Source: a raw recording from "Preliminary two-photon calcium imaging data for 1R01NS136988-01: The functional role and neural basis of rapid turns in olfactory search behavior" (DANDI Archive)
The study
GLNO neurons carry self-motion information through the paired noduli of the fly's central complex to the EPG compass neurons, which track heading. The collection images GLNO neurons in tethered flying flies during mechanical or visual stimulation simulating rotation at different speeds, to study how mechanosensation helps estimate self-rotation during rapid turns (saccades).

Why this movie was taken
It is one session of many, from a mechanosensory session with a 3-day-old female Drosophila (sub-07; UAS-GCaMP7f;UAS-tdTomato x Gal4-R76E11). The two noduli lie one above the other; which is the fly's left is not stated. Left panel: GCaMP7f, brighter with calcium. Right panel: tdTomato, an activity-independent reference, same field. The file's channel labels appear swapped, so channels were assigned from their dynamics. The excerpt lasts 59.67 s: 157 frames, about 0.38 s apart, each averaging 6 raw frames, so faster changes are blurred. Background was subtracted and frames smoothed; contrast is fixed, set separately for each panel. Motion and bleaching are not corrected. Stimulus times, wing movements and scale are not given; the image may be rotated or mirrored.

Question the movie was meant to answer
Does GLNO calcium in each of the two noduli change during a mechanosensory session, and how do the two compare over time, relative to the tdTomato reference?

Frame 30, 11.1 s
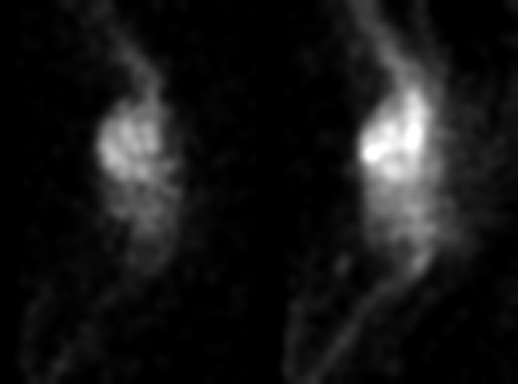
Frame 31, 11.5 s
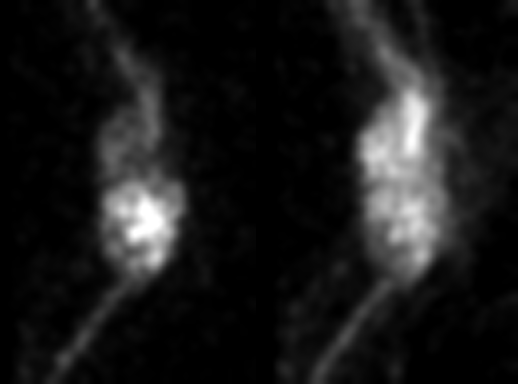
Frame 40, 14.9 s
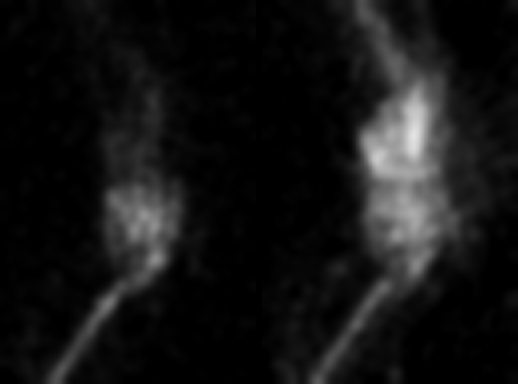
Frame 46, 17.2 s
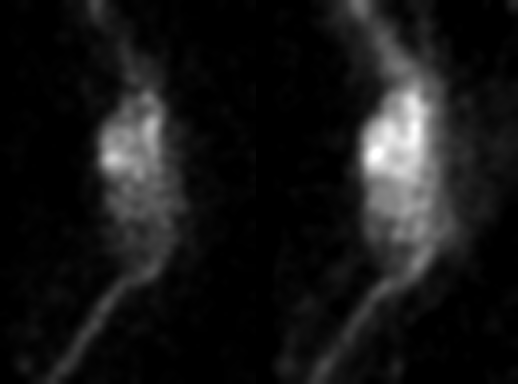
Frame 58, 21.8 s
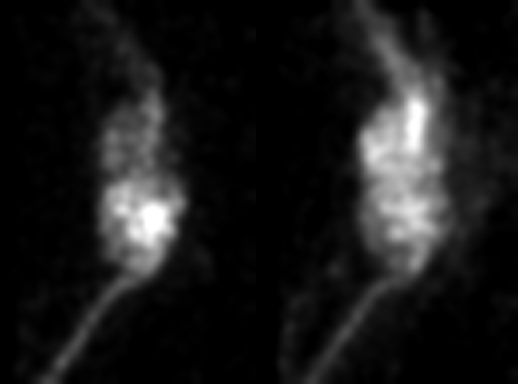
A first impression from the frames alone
Brain or focus shifts recur about every 4.8 s, at both halves of the calcium cycle. The notes link the shift mainly to upper onsets. Their logged shifts are at 10.7, 15.7, 20.3, 25.2, 34.8, 39.4, about 45.1-45.9 and 58.5 s, close to multiples of 4.8 s with beats near 30, 49 and 54 s not logged. The sheets show the second fibre at 11.1, 20.3, 25.2-25.6, 45.9 and 58.5 s. The shifts thus occur around upper and lower bursts alike and may timestamp a mechanical stimulus, or a postural reaction to it. The calcium onsets themselves are much larger than the label change. The shift was noted by eye, so missed beats are likely.

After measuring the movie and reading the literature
Brain jolts loosely follow a five-second beat
In one tethered fly given mechanical stimulation, the imaged brain region jolts on 8 of 13 beats of a loose rhythm of about 4.8 seconds, and the calcium switches between its noduli tend to follow the same rhythm, but no stimulus record shows what sets it and the calcium part was not seen in a second fly.

Two needed tests cannot be run: aligning to stimulus and wing records, and ordering shift and calcium on unaveraged frames. The test of the reader's own prediction went against it: raised shift occurs on 8 of 13 fitted beats, all 8 logged but 0 of 5 unlogged.

The movement itself is seen. At the listed times a red spot and a second fibre appear as the main lower neurite fades. Spot and neurite brightness oppose each other (r=-0.59), with mostly under 0.4 px of lateral displacement. This indicates focus change or local deformation. Six-frame averaging would blur such events rather than create the spot, but could hide brief shifts or alias a fast rhythm; I cannot test that without raw frames. The one-minute excerpt contains only 13 beats.

The rhythm is loose. Red PC1, the spot and neurite centre favour 4.7-4.85 s (p=0.023, 0.003, 0 of 300 surrogates), but neurite dips (p=0.20), red change speed (p=0.47) and a three-component test (p=0.11) do not establish it. Timing errors reach 1 s and phase concentration is weak.

Calcium gives the more interesting support. In this fly its speed of change, whichever nodulus rises, has a 4.8 s rhythm that survives green/red normalisation (0 of 600 surrogates). It is high on 7 of 13 beats, including 4 of 5 unlogged ones (p=0.031); normalised, 8 of 13 and 3 of 5 (p=0.016). But regressing out the shift removes 4.8 s as the best period (band p=0.087), a wider window weakens the beat test (p=0.068), and calcium speed shows no such rhythm in sub-01 (p=0.92) and only a trend in sub-02 (p=0.083).

The claim that both calcium halves carry shifts is only partly met. Shift accompanies upper onsets (n=16) but not clearly lower ones (n=14, p=0.16). Upper onsets on the beat carry more shift (2.00, n=11) than those off it (0.64, n=5).

Shift PC1 has a weak excess in the chosen band in two other mechanosensory flies (p=0.017-0.070 over two runs) and not in three visual flies, though another version is positive in visual sub-21, and detection power is only 50-67%.

An unlogged periodic stimulus is the leading explanation at about 40%; a self-paced steering rhythm and chance remain close. The cause is untested, and the claim applies to one fly. Z-motion in noduli imaging, corrected with tdTomato, is already known; only the timing would be new. The practical message is to correct axial motion before reading small calcium changes.

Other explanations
1. Self-paced steering or body rhythm (saccades, abdomen, proboscis) moves the brain and changes GLNO activity, no clock (about 30%). For: shift on 8 of 13 beats, jitter, association with upper onsets, zero-lag correlation 0.35. Against: beat term outweighs onset in regression (p=0.028); calcium high on unlogged beats without shift. Untested: no wing record.
2. Chance plus selection by eye in slow noise (about 25%). For: 8/8 logged but 0/5 unlogged, p=0.11 globally, several peaks of similar size, many signals and bands tried. Against: green/red calcium speed, 0 of 600 surrogates.
3. Data handling or scan artefact as the source of the rhythm (about 5%): six-frame averaging could not create the spot, but wingbeat or another fast rhythm sampled at 15.7 raw frames/s could alias; untested without raw frames. Spot appearance is focus-like rather than scan-like, and 4.8 s is 75.3 raw frames here but 62.8 in sub-02, which argues against a fixed frame-count join. Background grain near 26-27 and 47-48 s is unexplained.
4. GCaMP leakage into red or focus change mimicking calcium: leakage is visible in neuropil, but not a sole cause of a spot outside it. Focus could contribute to calcium speed; green/red normalisation argues against it, shift regression does not.

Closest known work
Nearest opened: PMC7793622 (passages). LNa inputs to the noduli imaged with GCaMP6f and tdTomato under airflow; red was subtracted from green to correct Z-plane fluctuation from brain movement. Same movement problem and remedy. Different neuron and stimulus. Left as new: only a loose 4.8 s timing and its overlap with GLNO switches in one fly; no such timing in the passages read.
PMC9518861 (passages): general two-channel motion correction.
PMC8846588 (passages): brain motion averaging 1.3 um in walking flies; not flight or periodic.
PMC5440168 (passages): P-EN activity in left and right noduli follows angular velocity; not GLNO, no shift.
PMC9477501 (passages): GLNO supply PEN neurons; anatomy.
PMC10103069 (opened, search terms gave no match).
PMC9651946 (not opened): mechanosensory feedback and head movement, a lead only.

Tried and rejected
Rigid registration: mostly below 0.4 px, noisy after 46 s. Second-fibre mean: best periods not 4.8 s, contaminated near 26 s. Simple periodograms: 4.7 s is one of several peaks. Rayleigh tests of shift peaks and onsets: weak or non-significant. Red PC2 of this movie is background grain. Injected 4.8 s pulses recovered in 20/30 and 15/30 runs, so visual negatives are weak. Visual movies have their own significant peaks (sub-30 shift 7.5 s; sub-20 and sub-30 calcium 6.2-6.3 s). 
Corrections to my first draft: 'pre-set band' was wrong for; the a check 'ca' statistic mixes speed with signed contrast and is not calcium speed alone. P-values are uncorrected for the many signals and bands tried. Checks failed on syntax.

